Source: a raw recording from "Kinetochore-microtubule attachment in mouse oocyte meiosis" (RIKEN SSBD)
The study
The authors ask how the stability of kinetochore-microtubule attachments is regulated in space and time during meiosis I in mouse oocytes. They consider Aurora B/C kinase, PP2A-B56 phosphatase, the kinetochore protein BubR1 and the stretching of bivalents (paired homologous chromosomes).

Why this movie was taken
It is one of a set of oocytes expressing mEGFP-BubR1, either wild type or a mutant the archive names 3A, made to compare the two. Which form this oocyte had is not recorded, and the meaning of "CAD" in the file name is not explained. Left panel: confocal fluorescence, mEGFP-BubR1 green, H2B-mCherry (chromosomes) magenta, a maximum projection of 17 planes 1.5 µm apart, so depth is lost. Right panel: transmitted light, middle plane only. Field 30 µm, 0.068 µm per pixel; 65 frames about 15 min apart, 0 to 958.5 min. The stage at the first frame is not recorded. 20 frames are missing and black. Jumps of the whole field are probably re-centring. Images are smoothed, gamma 0.8, with fixed contrast per channel, so a weak channel may be mostly background; bleaching is uncorrected.

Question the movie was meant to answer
Where is BubR1 relative to the chromosomes over time, and how do the chromosomes behave in an oocyte expressing this form of it?

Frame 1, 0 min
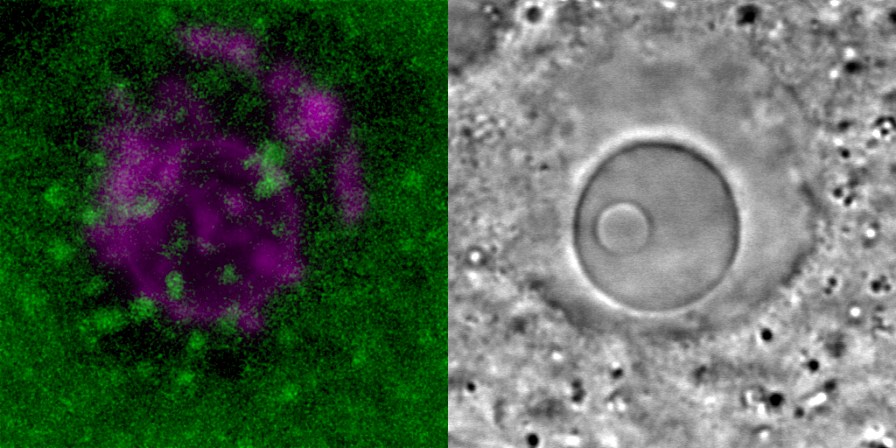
This is a fully grown mouse oocyte still in prophase I, with its nucleus (the germinal vesicle) intact. A smooth, granule-free nucleoplasm about 20 µm across is set off from the granular cytoplasm, and it holds a nucleolus about 11 µm wide with a vacuole-like inclusion.

H2B-mCherry shows chromatin gathered around the nucleolus and in blocks reaching toward the nuclear periphery, not yet resolved into separate bivalents. Fully grown oocytes often wrap chromatin around the nucleolus, and this one seems to do so at least partly. mEGFP-BubR1 is mostly cytoplasmic and weaker over the nucleus, as expected if the envelope excludes it. The few brighter patches over the chromatin could be early kinetochore or centromere signal, or cytoplasmic clusters above or below the nucleus, since the projection loses depth.

When meiosis resumes, the envelope breaks down, bivalents condense, and a spindle assembles without centrioles. Kinetochores then capture microtubules, and Aurora B/C destabilises attachments while PP2A-B56 opposes it. From other work, BubR1 recruits PP2A-B56 to kinetochores and also serves the spindle checkpoint. The experiment asks whether this oocyte's BubR1, wild type or 3A, loads onto kinetochores and whether its bivalents align, stretch and separate. None of that has begun.

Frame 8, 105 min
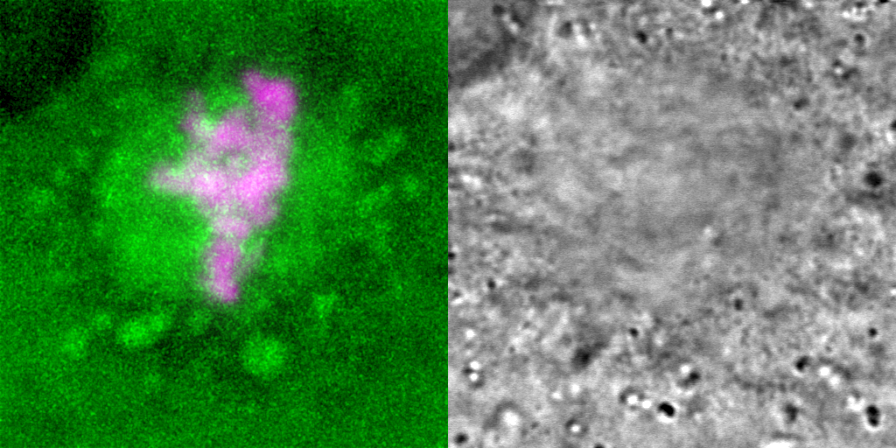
The oocyte has resumed meiosis: between 75 and 105 min its nuclear envelope broke down and its nucleolus disassembled. The nucleus and nucleolus were intact at 75 min, but now only a granule-poor region with no border remains, so the breakdown itself was fast. Preparation was slower: by 60-75 min the outlying chromatin had drawn in toward the nucleolus, the nucleolar inclusion had gone, and the BubR1 clusters around the nucleus had enlarged. CDK1 activation probably drives all this. The chromatin has now condensed and gathered into one irregular mass about 15 µm long, with H2B-mCherry brighter and individual bivalents still unresolved.

With the barrier gone, mEGFP-BubR1 fills the former nuclear area and is brighter there than in the surrounding cytoplasm, probably because few organelles occupy that space, perhaps with some binding to early microtubules. BubR1 also overlaps much of the chromatin but is no brighter over it than just beside it, so this overlap is no evidence of kinetochore loading. The general BubR1 signal rose before breakdown, probably as the protein was still being made.

The BubR1 patches seen earlier over chromatin were more likely cytoplasmic clusters, since similar bodies surround the nucleus and shift between frames.

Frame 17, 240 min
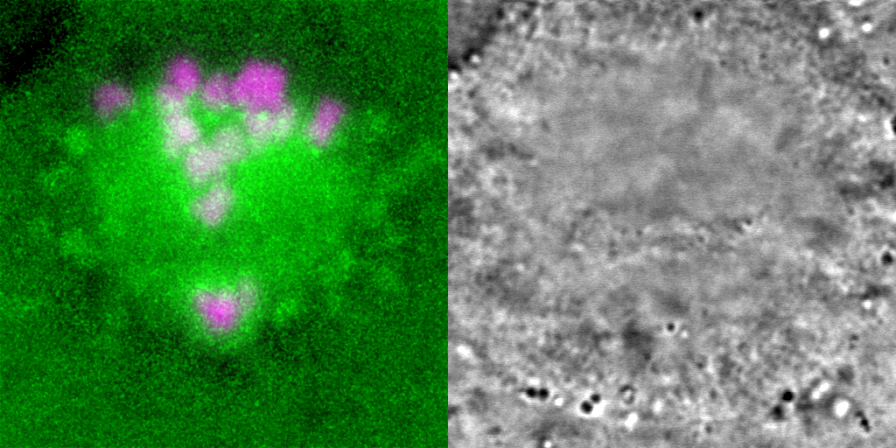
The oocyte has entered prometaphase: its chromatin mass has broken up into compact bodies, probably individual bivalents and small groups of them, which are spreading apart. By 150 min one small group had already separated from the rest, and it now sits about 7 µm from its nearest neighbour, centre to centre, at the opposite edge of the BubR1-rich zone. The main group then loosened more gradually, and by 240 min its outer members fan along one side of that zone.

Growing microtubules probably drive this. In other mouse oocytes, acentriolar microtubules first form a spherical, apolar spindle, and chromosomes travel along its surface to a belt before it elongates (PMC12457643). The mEGFP-BubR1 zone has brightened and become rounder, with chromosomes at its margin, which fits enrichment in a spindle region, although organelle exclusion could still contribute.

BubR1 overlaps the inner bivalents and one side of the isolated group, but it is no brighter there than beside them, and kinetochore spots remain unresolved. No metaphase plate has formed, and the oocyte is already slow: three others of the same set, of unrecorded construct, had mostly separate bivalents with clear BubR1 spots within about 1.5 hours of envelope breakdown, whereas here bivalents still cluster after more than two hours.

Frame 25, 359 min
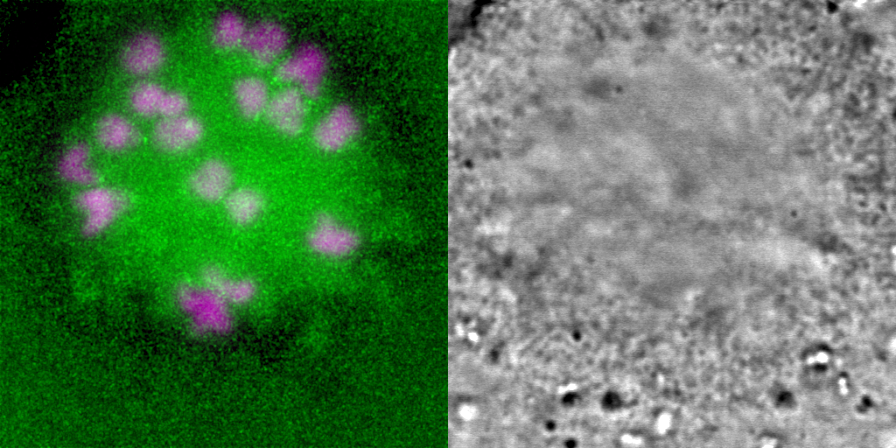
The oocyte is still in prometaphase, and its bivalents are resolving from one another and spreading over a rounded, probably spindle-containing domain. The crowded group opened out by 300-315 min. Some outer members then moved down the sides toward the isolated group, which itself loosened into two or three bodies. By 359 min about 17-18 chromatin bodies are visible, close to the mouse's 20 bivalents. Most lie along the domain's rim; the few over its centre could be on its upper or lower surface. This supports outward microtubule-driven transport onto a ball.

The BubR1-rich, granule-poor domain has kept about the same size and has no clear long axis, so bipolarity is not evident. About 4.5 hours after envelope breakdown there is still no chromosome belt or plate. This is late: three other oocytes of the set gathered a chromosome band on a lengthening spindle within about 3-4 hours. The constructs are unrecorded, so the lag cannot be attributed to this BubR1.

Faint BubR1 points appear beside some bivalents from 270 min, clearest around 315 min, and lie next to chromatin more often than chance would place them, so some are probably kinetochores. They are few, about five per frame against twenty or more in the other oocytes, and rarely paired. Most BubR1 remains diffuse, and the surrounding cytoplasmic patches have faded.

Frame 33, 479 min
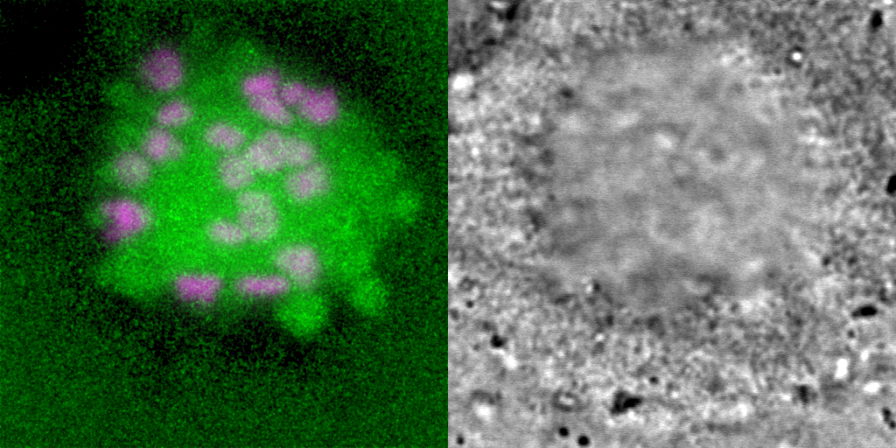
The oocyte is still in prometaphase more than six hours after envelope breakdown, with its bivalents rearranged but not assembled into a plate. The granule-poor, BubR1-rich domain has contracted by roughly 15-25% since 359 min, drawing the bivalents closer together, perhaps as microtubules pack more tightly. The bivalents along one flank moved inward between 374 and 404 min, leaving several micrometres of BubR1-rich domain free of chromosomes there. Others still mark much of the remaining rim. The formerly isolated group has resolved into separate bodies, some of them rods about 3 µm long lying roughly parallel from 404 min. Microtubule pulling could be stretching these bivalents along a shared axis, but they might simply have turned side-on.

The BubR1 domain now has a sharper contrast with the surrounding cytoplasm, and BubR1-rich lobes have grown from its edge, prominent by 464 min. Microtubule bundles or pole-like assemblies could form them; so could clusters of BubR1. They point in several directions, so they do not establish bipolarity.

The few BubR1 points remaining no longer favour the neighbourhood of bivalents, although the spindle-region signal is as bright as before, so the weak kinetochore-like signal has faded without a plate having formed. The strong diffuse signal could still hide low loading.

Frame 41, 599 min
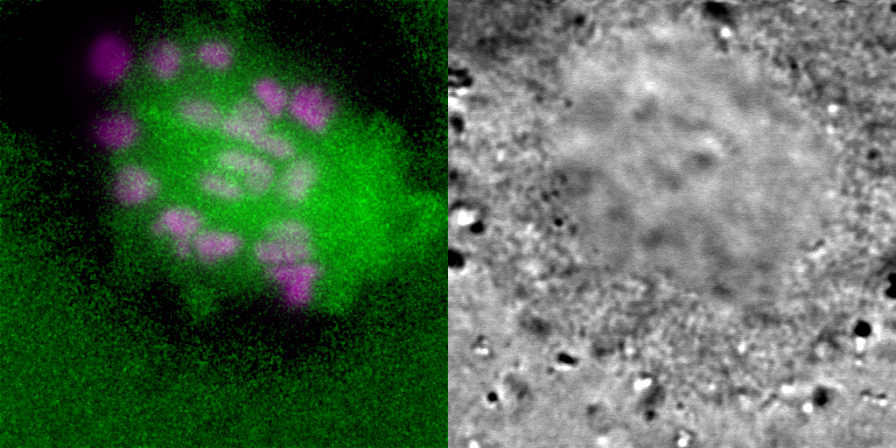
The oocyte's presumed spindle domain is becoming asymmetric, but about 8.5 hours after envelope breakdown it still has neither a chromosome plate nor anaphase. The granule-poor region has lengthened into an oval, and the rods near its centre have turned since 539 min to lie roughly along its long axis by 584-599 min. Microtubules pulling along a developing axis could explain this, though rotation of the whole spindle might also contribute.

Bivalents still ring much of the domain, while the cleared flank holds the brightest BubR1. The rounded lobes beside the lower bivalents faded by 539 min, so they were unlikely to be stable poles. On the opposite side, one chromatin body has come to lie outside the BubR1-rich zone and shows no BubR1 spots. This suggests that much of the earlier overlap was diffuse or projected signal, though weak kinetochore loading remains possible. The BubR1-poor surroundings match granular cytoplasm, supporting exclusion by organelles.

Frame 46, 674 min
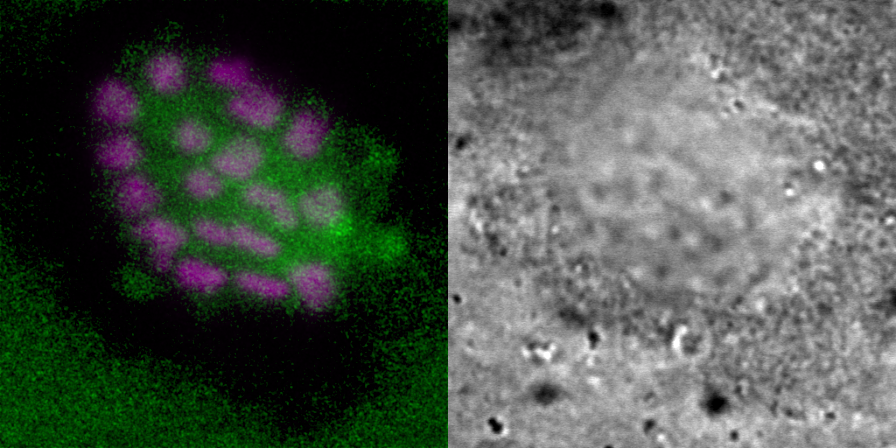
The oocyte remains in prometaphase nearly 10 hours after envelope breakdown: its bivalents are more evenly dispersed and more often elongated, but form no plate and show no anaphase. Several central and lower rods lie roughly parallel, pointing toward the formerly wide, chromosome-free flank. That flank narrowed into a BubR1-rich tip by 659 min. Microtubules converging there could explain both, making a developing pole plausible; no matching tip is evident opposite, where bivalents still line the rim.

By 674 min the tip had broken into smaller patches, so a stable pole is not established. BubR1 in the domain dropped, and a BubR1-poor shell around it widened, while distant cytoplasm dimmed less. BubR1 loss, a smaller spindle region and organelles gathering around it could contribute, as could focus drift; uniform bleaching alone fits poorly. The dimmer background still reveals no paired kinetochore spots. One bright patch beside a bivalent could be kinetochore-associated or simply overlap in projection.

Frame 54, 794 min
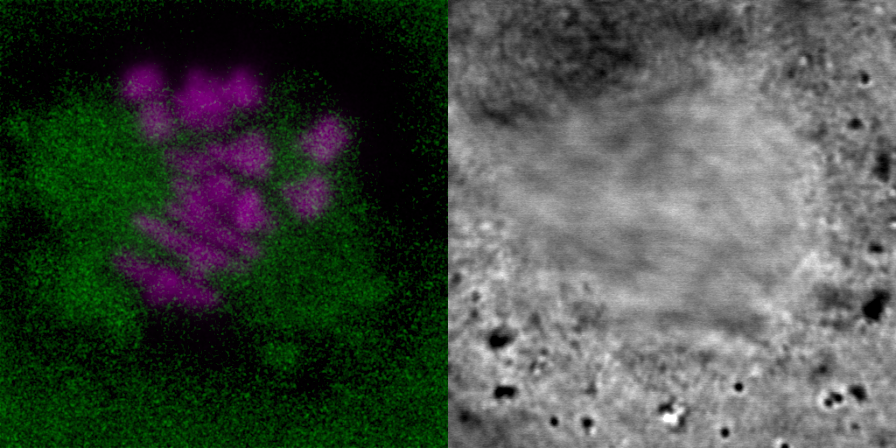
The oocyte's spindle is probably becoming bipolar, and its bivalents are congressing toward a midzone nearly 12 hours after envelope breakdown. Bivalents on the left rim moved inward first, by 719 min, and a BubR1-rich, chromosome-free territory opened behind them. It widened through 749 min, so by 794 min such territories flank a chromosome band on two opposite sides. The granule-poor region has stretched across the band and now shows faint streaks along that axis, possibly microtubule bundles.

The lower rods lie obliquely to nearly parallel with this axis and look longer, as expected if opposing microtubules stretch bivalents, though overlap may exaggerate their length. The band remains loose, with two bivalents still off to one side, and no anaphase separation is visible.

The bright BubR1 patch on the right moved outward until 734 min, then dispersed by 749 min, so it was not a lasting pole marker. BubR1 is now stronger in the chromosome-free flanks than over chromatin. Paired kinetochore spots remain unseen; low kinetochore loading would fit, but weak spots could be missed.

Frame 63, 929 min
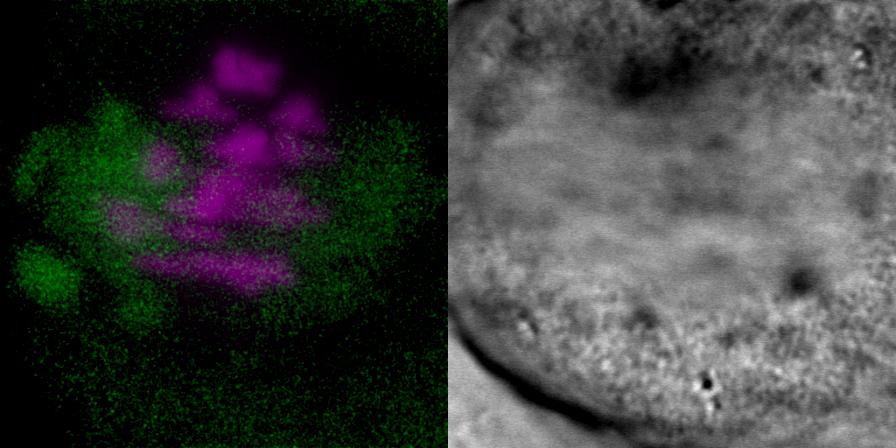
The oocyte's spindle is now more clearly bipolar and lies closer to the cortex, yet the oocyte remains in prometaphase about 14 hours after envelope breakdown. The chromosome band has narrowed along the spindle axis, with BubR1-rich territories still on both sides. The granule-poor region spans most of the field, and between 839 and 929 min its fibre-like streaks and the chromosome rods turned together by about 30 degrees, so the whole spindle probably rotated. One rod reaches about 10 µm, which fits strong bivalent stretching unless several bivalents overlap.

The oocyte surface entered view by 824 min, suggesting spindle migration toward it; in other oocytes actin filaments nucleated around the spindle by formin-2 drive this (PMC6959240), though a focus change may contribute.

Two faint bivalents lie toward the cortical pole, so congression is incomplete. Others stay compact at one end of the band, in line with it but near the spindle's side, where pulling may be weaker. No anaphase is visible, whereas three other oocytes of the set entered anaphase I about 5.5-8 hours after envelope breakdown, so this one is delayed, possibly through the checkpoint.

Cytoplasmic BubR1 fell sharply between 794 and 854 min, perhaps partly from a focus change. BubR1 patches near the cortex shift and reshape, and kinetochore spots remain unseen.

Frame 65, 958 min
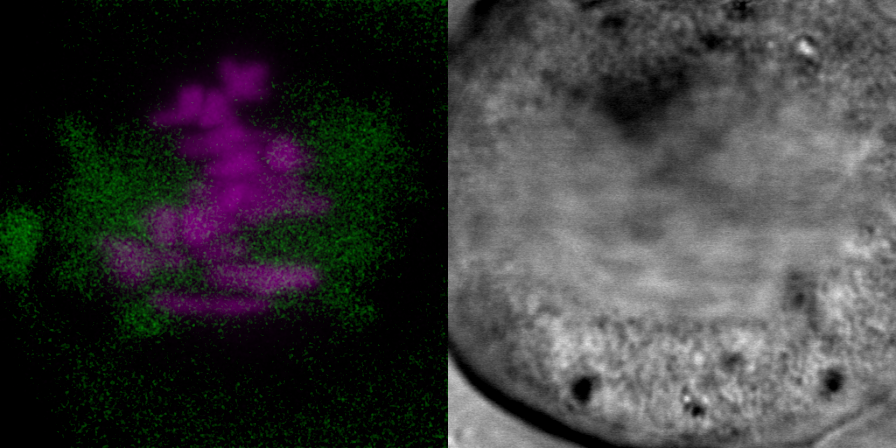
At the end of the recording, about 14.5 hours after envelope breakdown, the oocyte is still in meiosis I, with a largely bipolar spindle but no visible anaphase. Its bivalents form a more continuous band across the spindle, with mEGFP-BubR1 territories of similar strength on both sides. Two chromatin bodies still lie toward the left pole, so congression is incomplete. A checkpoint-supported delay remains plausible, but unstable attachments or poor oocyte health could also explain it.

The 10 µm rod noted earlier was probably overlapping bivalents: two offset rods, each about 7-8 µm long, now lie there. They still run along the spindle fibres, which fits strong stretching by opposing microtubules. Compact bivalents persist at the opposite end of the band, so stretching is uneven.

BubR1 never formed convincing paired kinetochore spots in this oocyte, apart from a few faint points in early prometaphase; it remained mainly diffuse in the spindle region, with mobile patches near the cortex. Three other oocytes of the set showed clear BubR1 spots at most bivalents and reached anaphase, so this oocyte stands apart in both respects. Weak kinetochore binding could be hidden, and with every construct unrecorded neither the localisation nor the delay can be assigned to wild-type or 3A BubR1.

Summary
Meiosis I requires an oocyte to build a spindle without centrioles, align its bivalents and then separate homologues. This oocyte began in prophase I, broke down its nuclear envelope between 75 and 105 min and condensed its chromatin into one mass. By 240 min the mass was resolving into bivalents, and by 359 min most lay around the rim of a rounded, BubR1-rich, granule-poor domain, probably a microtubule ball. The domain contracted by 479 min, without a plate forming, and became oval by 599 min, but a pole-like tip seen at 659 min did not persist. Between 719 and 794 min the bivalents gathered into a band with chromosome-free territories on both sides, which indicates a spindle becoming bipolar. The band then narrowed and the spindle turned near the cortex; at 958 min rods 7-8 µm long lay along its fibres, probably stretched by opposing pulls. Congression was still incomplete and no anaphase occurred, about 14.5 hours after envelope breakdown. Three other oocytes of the set formed a band within about 3-4 hours and entered anaphase after about 5.5-8 hours. Microtubules were unlabelled, so their role is inferred.

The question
The movie answers this partly. BubR1 was mainly cytoplasmic at 0 min, then enriched through the presumed spindle domain (240 and 599 min). It overlapped many bivalents but was no brighter over chromatin than beside it, and at 794 and 958 min it was stronger in the chromosome-free flanks. A few faint points beside bivalents at 270-374 min probably include kinetochores, but convincing paired spots never appeared. The three other oocytes showed such spots at most bivalents in prometaphase, so loading here was weak relative to the diffuse pool, though projection and later dimness could hide some. Bivalents spread to the rim (by 359 min), congressed late and incompletely (794-958 min), and some elongated without separating. Because no oocyte's construct is recorded, the set shows that this one is unusual but not whether that reflects wild-type or 3A BubR1, its expression level or poor health.

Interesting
First, the oocyte took about 11 hours from envelope breakdown to an evident chromosome band, roughly three times longer than the three other oocytes. Slow microtubule sorting, or weak kinetochore help in organising the spindle, could explain this; kinetochores are known to promote spindle bipolarization in mouse oocytes (PMC7253481). I am confident of the sequence and the delay, but not of the cause. Imaging a microtubule marker in matched uninjected, wild-type and 3A oocytes would test it.

Second, neighbouring bivalents differ: at 958 min some are long rods along the fibres while others stay compact at one end of the band. In mouse oocytes with reduced KIF11, only partly bipolar spindles stretch bivalents in the inner equator but not the outer, and anaphase is delayed (PMC12457643), so weak bipolarity could explain both features here. Overlap and orientation make me only moderately sure. Three-dimensional tracking with a centromere marker, then fixation for cold-stable kinetochore fibres, would help.

Third, BubR1 fills the spindle region and a BubR1-poor shell surrounds it (599-958 min). Other oocytes of the set also had BubR1-rich spindles with poorer cytoplasm beside them, so this is not peculiar to the delayed cell. Organelles may exclude the protein from the shell, as endoplasmic reticulum-like vesicles and then mitochondria layer around the spindle (PMC6959240), or the spindle may bind it. Comparison with free mEGFP, organelle labelling and microtubule depolymerisation could separate these explanations.

